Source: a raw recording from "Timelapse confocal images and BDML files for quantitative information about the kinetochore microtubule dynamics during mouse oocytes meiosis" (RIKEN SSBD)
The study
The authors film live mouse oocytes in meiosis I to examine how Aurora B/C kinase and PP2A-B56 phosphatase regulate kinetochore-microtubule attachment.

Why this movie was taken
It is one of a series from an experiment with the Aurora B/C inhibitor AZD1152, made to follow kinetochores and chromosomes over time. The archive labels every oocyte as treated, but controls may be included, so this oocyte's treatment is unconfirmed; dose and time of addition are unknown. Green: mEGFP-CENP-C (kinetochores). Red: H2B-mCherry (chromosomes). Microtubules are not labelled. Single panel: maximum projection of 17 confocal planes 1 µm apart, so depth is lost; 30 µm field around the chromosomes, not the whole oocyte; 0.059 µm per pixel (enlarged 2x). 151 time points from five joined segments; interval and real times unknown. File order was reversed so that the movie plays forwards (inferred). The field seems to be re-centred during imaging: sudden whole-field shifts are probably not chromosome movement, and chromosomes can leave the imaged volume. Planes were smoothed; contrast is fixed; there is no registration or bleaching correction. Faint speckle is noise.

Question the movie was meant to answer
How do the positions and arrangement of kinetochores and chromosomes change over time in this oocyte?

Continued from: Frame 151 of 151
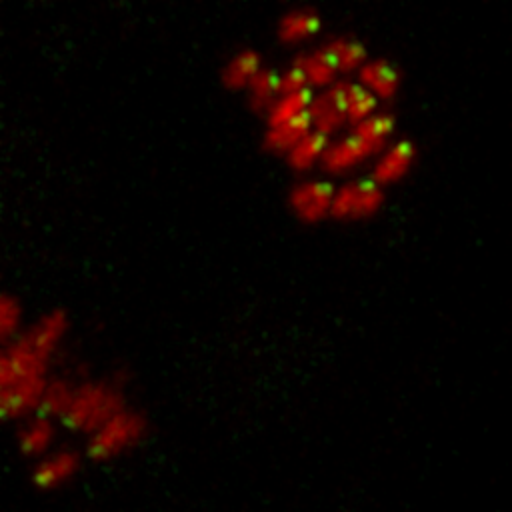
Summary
In meiosis I, an oocyte must turn 20 crossover-linked homologue pairs (bivalents) toward opposite poles before cutting the cohesin that joins them. At frame 1 the chromatin is diffuse and centromeres are partly clustered, as in late prophase I. Chromatin collapsed and compacted around frames 7–11, probably as the nuclear envelope broke down, and by frame 20 bivalents formed a prometaphase belt with many CENP-C spots facing inward. The belt opened to about 20 µm by frame 25. Around frames 37–64, bivalents reoriented one by one, homologous kinetochores parting to about 4–5.5 µm along a shared axis, as expected if microtubules pulled from opposite poles. Bivalents congressed mainly in frames 66–71 and made a staggered plate by 78, which loosened and tightened repeatedly, then packed to about 9–10.5 µm in frames 138–147. Homologues let go between frames 147 and 148, CENP-C leading, and their groups were still parting at 151. Separase cleavage of arm cohesin probably triggered this, while protected centromeric cohesin held sisters together.

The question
The movie answers the descriptive question clearly in outline. Kinetochores go from clustered (frame 1) to mostly inward-facing in a belt (20–47), to opposite ends of stretched bivalents (57–64), to opposite flanks of a plate (78–147), and finally to the leading ends of two separating groups (148–151). Individual paths are only partly resolved, because projection, crowding, re-centring and chromosomes leaving the volume obscure pairing. Rates are unknown without the interval. Attachment is inferred, since microtubules are unlabelled. The movie cannot show what Aurora B/C does, because treatment is unconfirmed. Three other oocytes of the series differ among themselves: two (120716_L5, 120713_L4) also form a plate and segregate, while one (120713_L9) scatters its bivalents, never forms a plate and clumps its chromosomes without visible segregation. This oocyte resembles the first two, but none is labelled as a control.

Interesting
1. Bivalents stretched before aligning: some reached about 5.5 µm in frames 57–58, with no plate. Oocytes L5 and L4 also show stretched bivalents before a complete plate, and other work describes spindle elongation stretching homologues, which then align at the equator (PMC12457643). I am confident of the stretch, less of its cause here. Label microtubules, track in 3D and test for cold-stable kinetochore fibres.

2. The plate loosened repeatedly, from about 11–14 to 15–20 µm (near frames 88, 110–113, 121 and 129), while straying bivalents kept CENP-C at both ends, then tightened to its narrowest just before anaphase. This could reflect unequal pulling or a changing spindle rather than lost attachment. Confidence is moderate, since tilt alters projected length. Track spindle poles and bivalents together, and perturb chromokinesins or microtubule turnover.

3. One bivalent at the plate's edge looked one-sided until frame 83, yet was probably bioriented already: two overlapping bivalents holding steady spans of about 3.4 and 5.5 µm explain the same CENP-C spots. Projected same-side pairs can thus mimic mono-orientation. Confidence is moderate, because the overlap is never resolved in depth. Track kinetochores in the original 3D stacks, with confirmed AZD1152 and control oocytes.

